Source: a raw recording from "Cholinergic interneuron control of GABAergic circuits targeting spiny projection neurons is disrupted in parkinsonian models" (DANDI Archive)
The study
Cholinergic interneurons release acetylcholine, which acts on GABAergic interneurons that regulate spiny projection neurons. The authors ask how this circuit works in healthy mice and in Parkinson's models.

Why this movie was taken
It is one of many trials measuring electrically evoked acetylcholine release in control and model mice. This is a control (male C57BL/6, mouse 2, slice 3, field 1, trial 2): striatum in a live 280 µm sagittal slice, two-photon imaging at 920 nm of GRAB-ACh3.0, a membrane sensor that brightens when it binds extracellular acetylcholine. Left: fluorescence, fixed contrast. Right: dF/F against the 3 s before the pulse, -20% (black) to +150% (white). The field is a disc 50 µm across (0.13 µm per displayed pixel); black corners and central dot are unscanned. 135 frames, about 0.05 s apart, run from 0 to 6.884 s. A single electrical pulse is logged at 4.95 s (about frame 97), from a bipolar electrode outside the field, so under 2 s follows it. Frames are smoothed in space and over 3 time points, blurring onsets; flicker is photon noise; motion and bleaching are uncorrected. Any drug in this trial is not specified. No structures are labelled.

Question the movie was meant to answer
Does extracellular acetylcholine signal change around a single electrical pulse in control striatum, and if so when, where and by how much?

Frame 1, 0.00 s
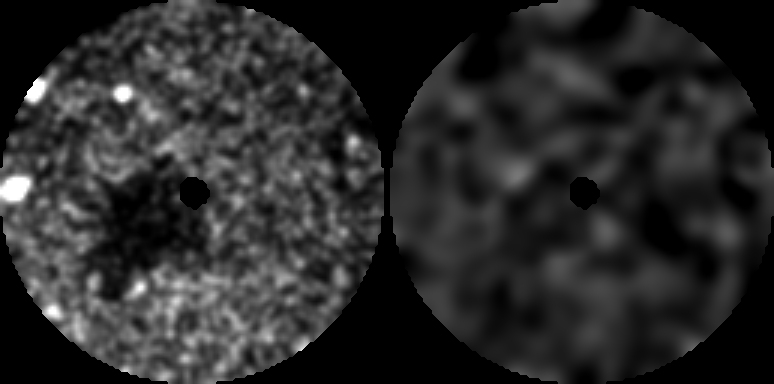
The striatal neuropil here is at rest, about five seconds before the stimulus, with the acetylcholine sensor near its baseline. GRAB-ACh3.0 sits in the membranes of expressing cells and gives a fine, grainy glow across most of the field, as expected for densely packed thin dendrites and axons. The neuropil surrounds a dark area some 15 µm across, probably a cell body whose interior lacks membrane sensor, though a vessel is possible. The few compact, very bright spots may be autofluorescent deposits or sensor aggregates.

In striatum, acetylcholine comes mainly from sparse cholinergic interneurons, whose axons branch through the neuropil and often fire spontaneously in slices. Acetylcholinesterase clears the transmitter quickly, while muscarinic and nicotinic receptors carry its signal to spiny projection neurons, GABAergic interneurons and dopamine axons. A single pulse should excite cholinergic axons together, so the experiment asks how much acetylcholine that one volley releases in healthy tissue, and where.

For now, dF/F is weak and patchy around zero, with no coherent rise. The patches are of the size that smoothed photon noise would produce, so they cannot be read as local release. Some ongoing acetylcholine tone may be present, but it would be hidden within the baseline.

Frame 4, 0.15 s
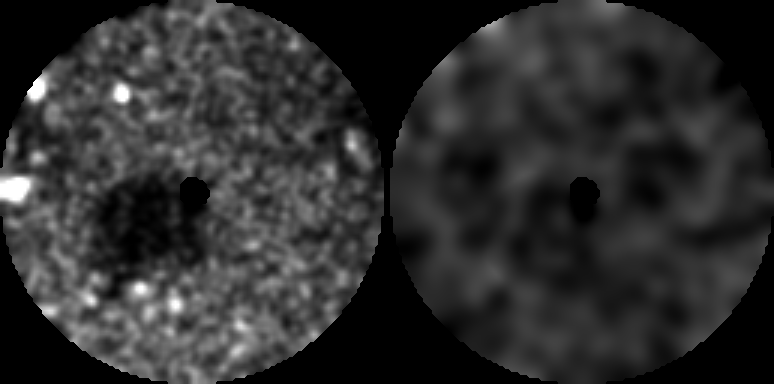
The striatal neuropil stays unstimulated, but its acetylcholine sensor is not yet at the reference level. Averaged over the field, fluorescence climbs by about 4% over these 150 ms, to roughly 8% above the mean of the last 3 s before the pulse. Other control recordings also begin several percent high, so the start of scanning and early bleaching or settling of the sensor are likelier causes than acetylcholine release, although spontaneous release cannot be excluded. Individual dF/F patches shift or fade from frame to frame without growing from a fixed site, which fits photon noise better than release from an axonal varicosity.

This does not mean the cholinergic axons are silent. In slices these interneurons fire on their own at roughly 3 to 10 Hz (PMC8878708), so their axons could maintain a low tone, with acetylcholinesterase balancing release. Small single events would be hard to separate from this noise.

The dim area keeps its place, and a cell body or vessel remains possible. The brightest compact spots also persist in place, consistent with deposits or sensor aggregates rather than transient release.

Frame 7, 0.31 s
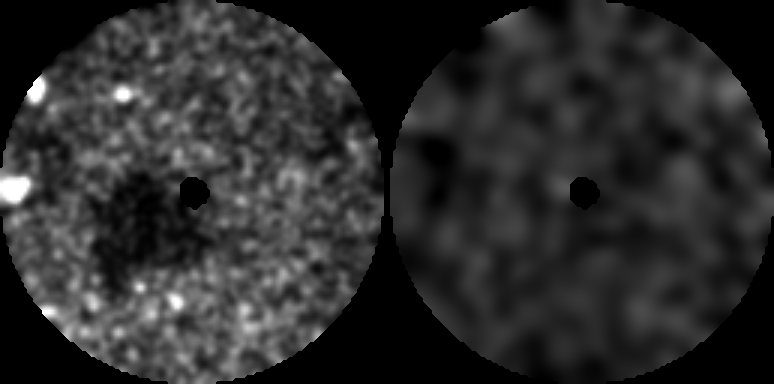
The striatal neuropil remains at rest, with no coherent acetylcholine release over this interval. The dF/F patches rearrange within about 0.1 s and never grow together. The faint rise near the field's edge, on the side away from the dark area, is no stronger than patches elsewhere. Local excursions look like roughly 20% or less, so a single varicosity's release could go unnoticed at this noise level, whereas many axons releasing together should lift most of the neuropil at once.

The lack of a shared rise argues against a large synchronous discharge of cholinergic axons here, but it cannot rule out sparse spontaneous firing or a steady tone. Some smaller bright spots, including one beside the dark area, dim while the largest persist. Noise or slight tissue movement through the focal plane could explain this, so it is not evidence of falling acetylcholine.

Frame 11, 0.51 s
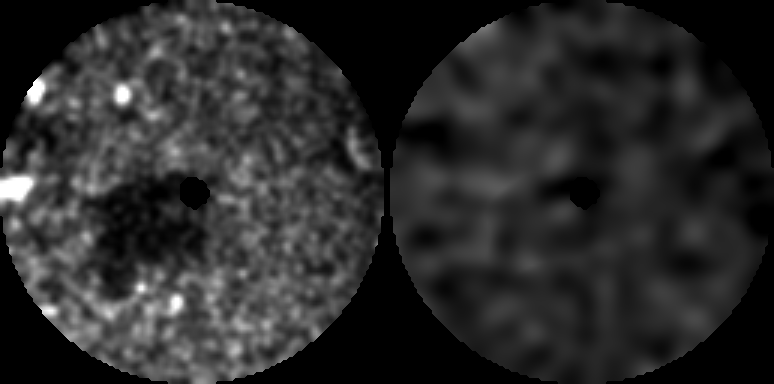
The striatal neuropil still shows no coherent acetylcholine release. The sensor's mean signal stays about 5 to 7% above the pre-pulse reference, and its patches keep rearranging with no lasting centre.

A thin curved profile lies at the field edge, on the side away from the dark area, with a dark zone beside it. This could be sensor-bearing membrane bounding a process, cell body or small vessel. Its sharpness varies between frames, and so does the dark area's border toward the field centre, but these changes are no larger than photon noise elsewhere in the neuropil. Neither structure can therefore be said to have moved, and the short local dips in dF/F at their edges do not report falling acetylcholine. Any tonic release stays unresolved within the baseline.

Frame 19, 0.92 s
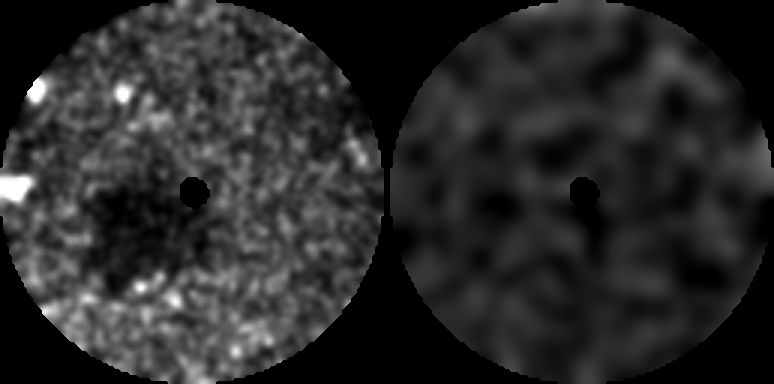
The acetylcholine sensor dims slightly across the whole neuropil during these 400 ms. Its mean signal is about 6% above the pre-pulse reference near 0.6 s but only 2 to 3% above it by 0.87 to 0.92 s, with no rise in between that would mark a spontaneous discharge of cholinergic axons. Other control recordings also lose several percent over their first second or so, so bleaching or settling of the sensor under the laser is a likelier cause than falling acetylcholine, though a slow decline in tone would look the same.

Superimposed dF/F patches still change shape or place between frames. One holds at 0.87 and 0.92 s at the field edge beside the curved membrane profile, without spreading into adjoining neuropil. Averaging over three time points makes noise last this long, so it is not good evidence of local release. The dark area keeps its size and place, and a cell body or vessel would both fit.

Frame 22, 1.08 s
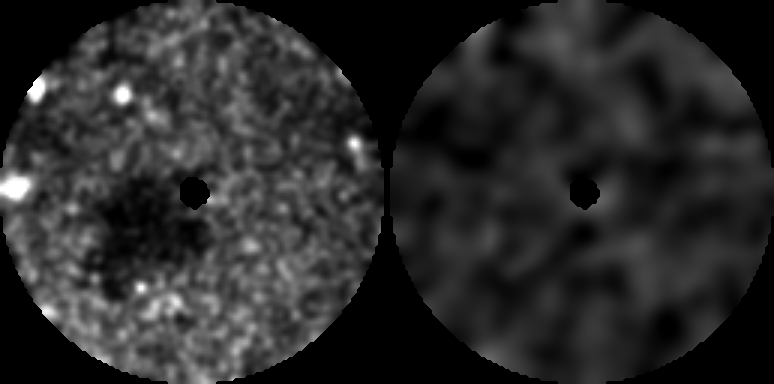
The striatal neuropil stays at rest, with no clear shared rise in the acetylcholine sensor: its mean changes by only about 1%, within the usual frame-to-frame scatter. The edge patch seen at 0.92 s shrinks by 0.98 s and has largely gone by 1.08 s, without spreading into the neuropil. Another faint patch, between the field centre and that edge, shows at 0.98 and 1.03 s and then weakens. Averaging over three time points makes even noise last two or three frames, so neither patch needs release to explain it.

A compact bright spot stands out on the curved membrane profile at 1.03 and 1.08 s, while dF/F there is only weakly raised. That part of the profile has been about twice as bright as its surroundings from the start, so it is probably a lasting fold of sensor-bearing membrane or a small deposit whose apparent shape varies with noise. The dark area shows no measurable change in extent. Sparse cholinergic firing remains unresolved.

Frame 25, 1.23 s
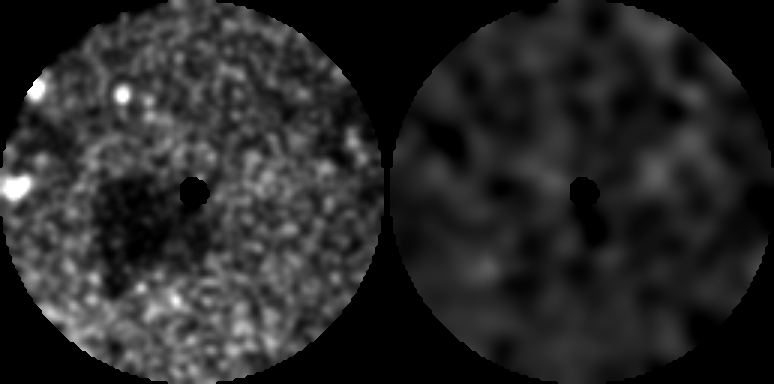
The striatal neuropil remains at rest, and the acetylcholine sensor again shows no shared rise. A weak dF/F patch beside the field centre, away from the dark area, is present at 1.13 and 1.18 s and fades by 1.23 s, just as another strengthens between the centre and the edge. Neither recruits the surrounding neuropil. Brief release from a few cholinergic varicosities could look like this, but so could photon noise carried across neighbouring frames by the time averaging, so I would not count either as release.

The compact spot on the curved membrane profile breaks into fainter grains by 1.23 s, while the large deposits stay bright. A dim structure can lose its outline to noise in single frames, so this does not show that the membrane has left. The dip at the dark area's border nearest the centre also stays within the noise, and reports neither tissue movement nor a fall in acetylcholine.

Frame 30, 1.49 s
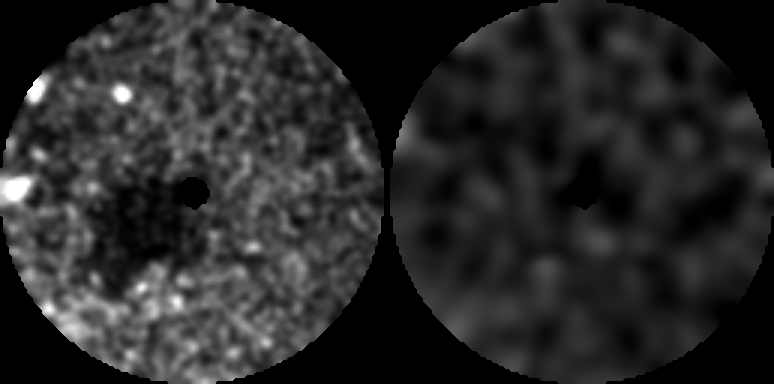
The striatal neuropil remains at rest, with no coordinated acetylcholine release over these 260 ms. The sensor's mean is steady to within about 1%, so the small decline of the first second has levelled off here. The dF/F patch between the field centre and edge weakens by 1.28 s and is lost by 1.34 s, without recruiting its surroundings. A small patch nearby, seen from 1.39 to 1.49 s, stays weak and does not spread. Such brevity could fit release from a few varicosities, but time-averaged noise explains it equally well.

The dip at the dark area's border nearest the centre disappears by 1.39 s, and another opens on a different side of the centre by 1.44 s. Such relocation is typical of noise. The dark area itself keeps its extent, and its identity stays open. Any tonic acetylcholine remains hidden in the baseline.

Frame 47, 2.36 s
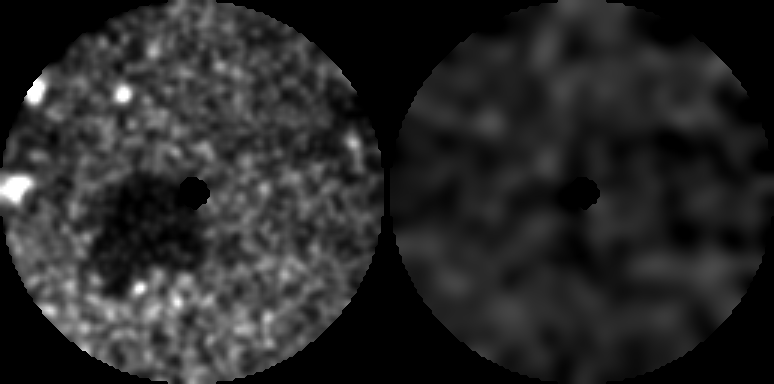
The striatal neuropil remains at rest for another 0.9 s, with no shared rise in the acetylcholine sensor that stands out from its frame-to-frame scatter of about 1%. A weak patch beside the field centre at 1.80 s is gone by 1.95 s, and another at 2.21 s is gone by 2.36 s. Neither outlasts the time averaging by much or recruits its surroundings, so noise explains them as well as brief release from a few varicosities. From 1.95 s the tissue is inside the 3 s reference window, and there is no step in mean sensor signal as it enters.

The compact spot on the curved membrane profile recurs in the same place from 1.80 to 2.36 s, as expected of a lasting membrane fold or small deposit. The dark area looks hazier in some frames and crisper in others, but its extent does not change, so noise is sufficient. A cell body or vessel both remain possible.

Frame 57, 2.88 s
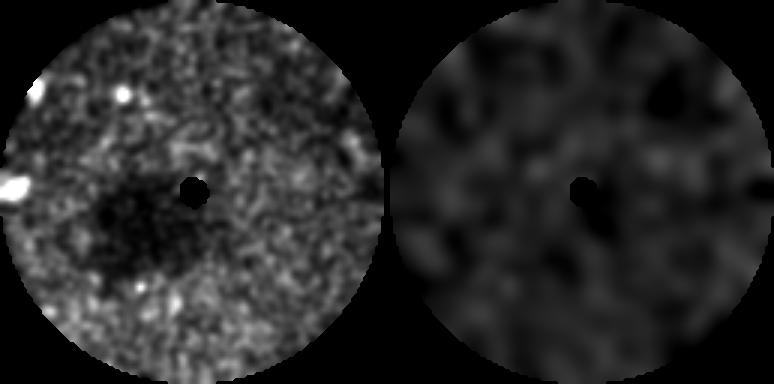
The striatal neuropil remains at rest for another half second, with no shared rise in the acetylcholine sensor. Weak dF/F patches near the field edge at 2.47 to 2.52 s and again around 2.77 s stay small and do not recruit their surroundings. Repeated release from nearby varicosities is possible, but patches just as weak come and go elsewhere, so noise is sufficient. Because these frames belong to the reference window, dF/F near zero is partly built in and says little about the absolute level of acetylcholine tone.

The compact spot on the curved membrane profile varies between faint, spot-like and streak-like while staying in one place. On average it keeps about twice the brightness of its surroundings, so the membrane is lasting and its changing outline is within noise. The dark area keeps its extent, which leaves both a cell body and a vessel possible.

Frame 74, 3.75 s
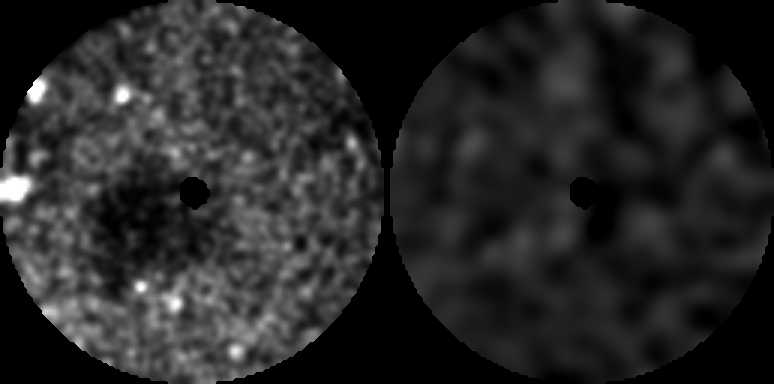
The striatal neuropil remains at rest for another 0.9 s, with no shared rise in the acetylcholine sensor. At 3.03 s a weak, broader band of raised dF/F crosses the neuropil between the field centre and the edge, but it is gone by 3.19 s, and the field mean does not leave its usual scatter. Release from several cholinergic varicosities could do this, yet the rise is no stronger than the patches that come and go elsewhere, so noise is sufficient.

The mean sensor signal slips by about 2 to 3% from the start to the end of this interval. Slow bleaching is the likeliest reason, since other control recordings drift the same way, but a small decline in tone could not be told apart from it. The streak on the curved membrane profile and the dark area both keep their places. Sparse spontaneous cholinergic firing, if present, is still below what these frames resolve.

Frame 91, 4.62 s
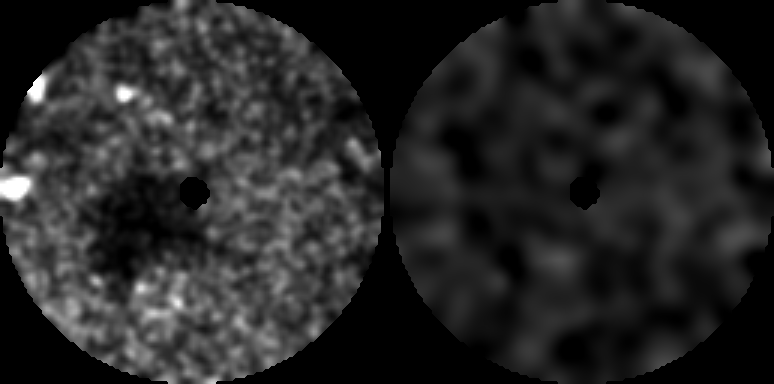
The striatal neuropil is still at rest about 0.3 s before the pulse, and the acetylcholine sensor shows no shared rise over this 0.9 s. A small dF/F patch between the field centre and edge at 3.90 s is replaced by a dip nearby at 4.06 s, and later patches are equally weak and scattered. Sparse firing of cholinergic axons could contribute, but noise is sufficient.

The useful result is the baseline itself. The field mean lies 1 to 2% below the 3 s reference, after a slow decline that probably reflects bleaching, and scatters by less than 1% around that level. No large synchronous discharge is under way, so a field-wide rise of even a few percent soon after 4.95 s would stand out and be hard to attribute to earlier activity.

The streak on the curved membrane profile is present in nearly the same place from 3.90 to 4.62 s, which strengthens the case for a lasting fold or thin process of sensor-bearing membrane. The dark area keeps its extent, without revealing whether it is a cell body or a vessel.

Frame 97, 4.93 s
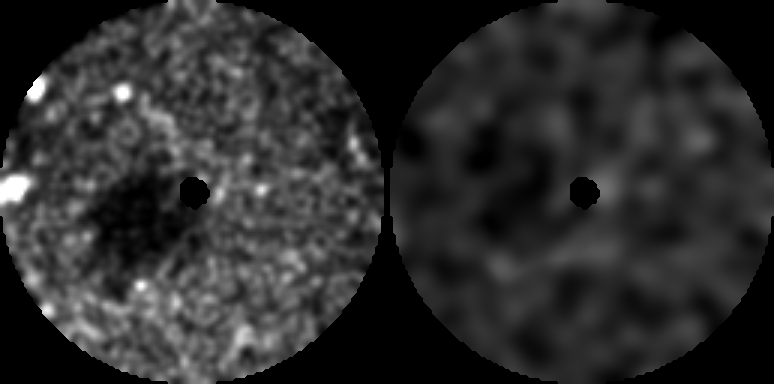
Acetylcholine release begins across the neuropil as the pulse arrives. At 4.93 s the sensor's mean signal is about 8% above its level in the preceding second, roughly ten times the frame-to-frame scatter, after a first hint of about 2% at 4.88 s. The rise is broad, covering every quarter of the field, as expected if many cholinergic axons are excited together. No patch at rest behaved this way.

The pulse is logged just after this frame begins, and averaging over three time points mixes in the next one, so a rise that really follows the pulse can appear here. It does not show release before the stimulus, and it places the onset only to within about 50 to 100 ms. That is too coarse to tell direct excitation of cholinergic axons from a fast relay through other cells.

The neuropil between a bright deposit and the field centre brightens too, and a thin strand there stands out, probably sensor-bearing membrane of a dendrite or other process. The dark area stays dim.

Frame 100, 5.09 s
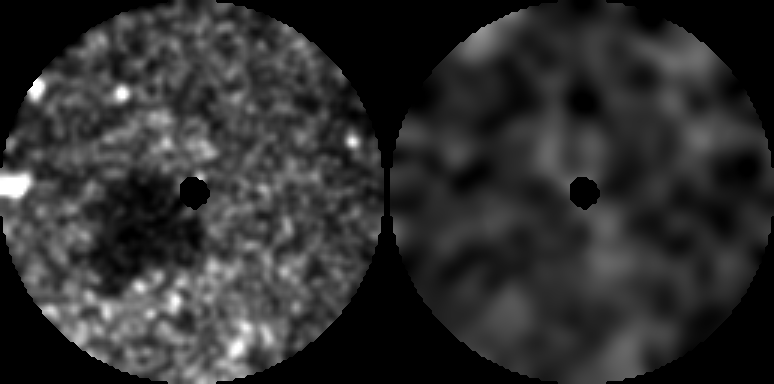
The pulse releases acetylcholine throughout this field. The sensor climbs to a peak at 4.98 to 5.03 s, about 14% above its pre-pulse level (near 13% against the 3 s reference), and is still about 12% up at 5.09 s. Roughly nine in ten patches of neuropil rise, and all four quarters do so by 11 to 19%. Such a synchronous, field-wide lift fits a volley in many cholinergic axons, whose varicosities release together while acetylcholinesterase and diffusion have only begun to remove the transmitter.

The response is uneven. The neuropil between the bright deposit and the field centre, past the end of the strand, gains about 25 to 30%, and clumps beyond the dark area are also strong. Denser release sites or richer sensor expression could explain this, but a single trial with this much noise cannot map individual varicosities. The dark area gains much less fluorescence than the neuropil, as a region with little sensor membrane should, so the rise is not a uniform electrical or optical offset.

The deposits shift by only about 0.1 to 0.2 µm around the pulse, too little to brighten the whole field.

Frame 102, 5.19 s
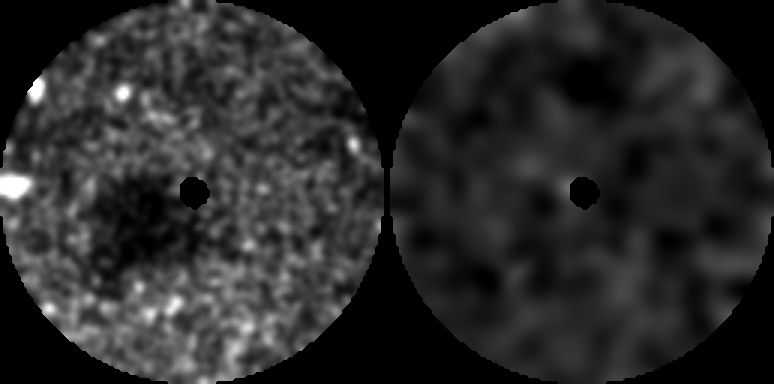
Acetylcholine is now being cleared faster than it is released. The sensor's mean signal falls from about 12% above the pre-pulse level at 5.09 s to 7% at 5.14 s and 4% at 5.19 s, so half the response is lost within roughly 0.1 s of its peak. The strong patches beside the field centre and beyond the dark area shrink with it, leaving weak remnants.

The sensor brightens only while acetylcholine is bound, so the fall means that free transmitter has dropped, blurred by unbinding from the sensor and by time averaging. Acetylcholinesterase probably does much of this. In other striatal slices, an acetylcholinesterase inhibitor prolongs single-pulse GRAB-ACh3.0 signals without clearly raising their peak (PMC13449880), and modelling suggests that diffusion dominates close to release sites (PMC8878708). A brief signal of this kind suits transmission that marks one volley and then resets, so receptors on interneurons and spiny neurons see a pulse of transmitter instead of a lasting change in tone.

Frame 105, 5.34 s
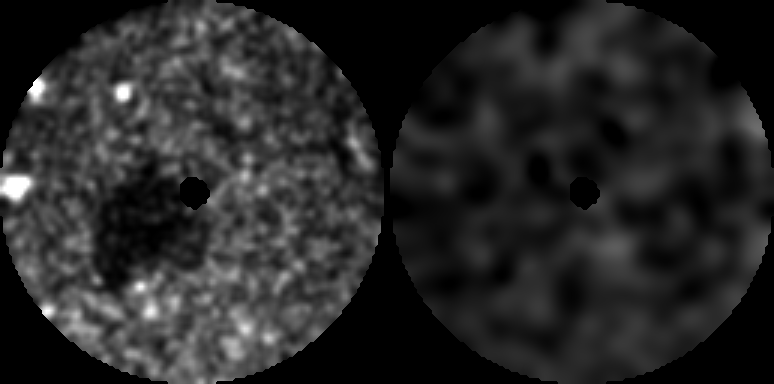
The evoked acetylcholine signal is fading into the baseline. The sensor's mean holds near 3.6% above its pre-pulse level at 5.24 and 5.29 s, then drops to about 2.4% at 5.34 s, some 390 ms after the pulse. This small tail could be the last acetylcholine being hydrolysed or diffusing away, or simply sensor that is slow to release its ligand. The movie cannot separate these.

The remaining dF/F is patchy. The small rise beside the field centre lasts through 5.24 s and is gone by 5.29 s, and another, on the far side of the centre, appears at 5.29 s and remains weak at 5.34 s. With the shared response nearly over, noise carried across neighbouring frames accounts for both as well as lingering transmitter does.

No second rise follows the first, so one pulse has produced one brief wave of release here, with no sign of rebound firing in the cholinergic network. The dark area keeps its extent.

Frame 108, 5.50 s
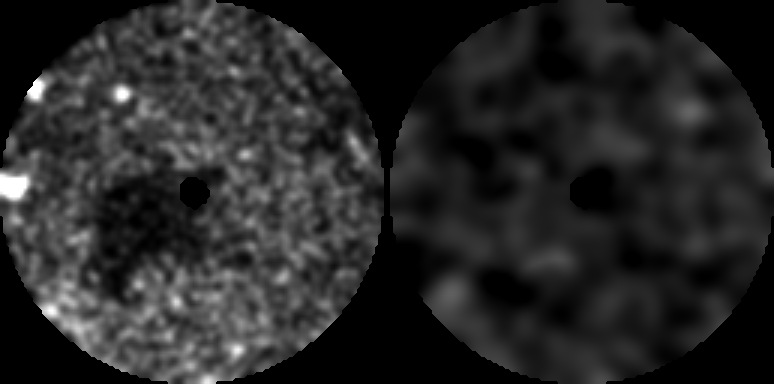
The neuropil has returned to rest about 550 ms after the pulse. The acetylcholine sensor's mean is within 1% of its pre-pulse level at 5.50 s, so the transmitter released by the volley has been cleared from this field as far as the sensor can tell.

Weak dF/F highs and dips now offset one another, as they did before stimulation. A patch between the field centre and edge strengthens at 5.45 to 5.50 s, and another holds at the edge beyond the dark area's far lobe. Neither recruits its surroundings, and both come too late for direct release by the pulse, though spontaneous release from a few varicosities or carried-over noise could produce them. The dip beside the field centre is likewise local, so it does not show a fall in acetylcholine below tone.

A full recovery within about half a second suggests that clearance is working in this slice. Saturated or blocked acetylcholinesterase would probably have left a longer tail.

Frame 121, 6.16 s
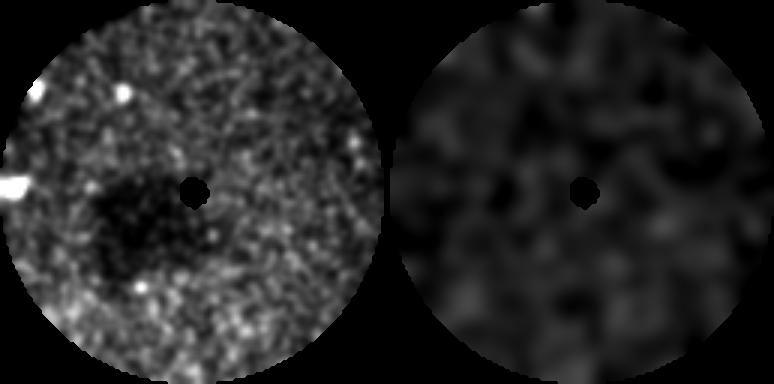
The striatal neuropil stays at rest about 1.2 s after the pulse. The acetylcholine sensor's mean lies within about 2% of its pre-pulse level throughout, so there is no delayed second wave and no sustained change in tone after the evoked transient. The small downward tendency continues the slow decline seen before the pulse, which favours bleaching over a pause in cholinergic firing.

A dip between the field centre and the curved membrane profile lasts from 5.96 to 6.16 s. Its confinement to one small area, with depth only about twice the usual local scatter, makes noise the likelier cause, since a pause in firing should lower acetylcholine more widely.

A compact spot beside the dark area's far lobe remains in the place it held at rest. It is probably a membrane fold or small deposit, and it reports nothing about release.

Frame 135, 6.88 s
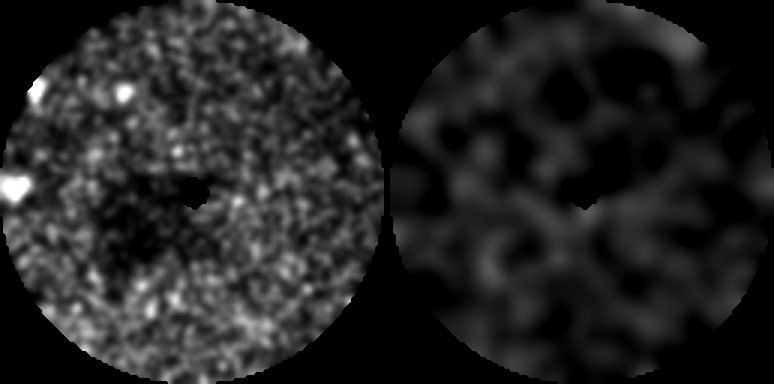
The striatal neuropil ends the trial at rest, with no second acetylcholine rise by 1.9 s after the pulse. The sensor's brighter patches near the curved membrane profile at 6.52 to 6.78 s change position and never recruit their surroundings, and the local dip seen up to 6.16 s is gone by 6.27 s. The field mean ends about 1% below its pre-pulse level, and about 3% below in the very last frame. This continues the slow decline of the resting period, so bleaching is enough to explain it. The broader dips at 6.88 s come with coarser grain, probably because the last frame has fewer neighbours to average, so they do not show acetylcholine falling.

For this field, then, the trial gives one evoked event: a field-wide rise beginning at the pulse, peaking near 14% within about 0.1 s, half gone about 0.1 s later and over by about 0.5 s. The cholinergic axons here were recruited, and the sensor could report their release. Repeated trials would be needed to tell whether the modest size reflects few recruited axons, low release or weak expression.

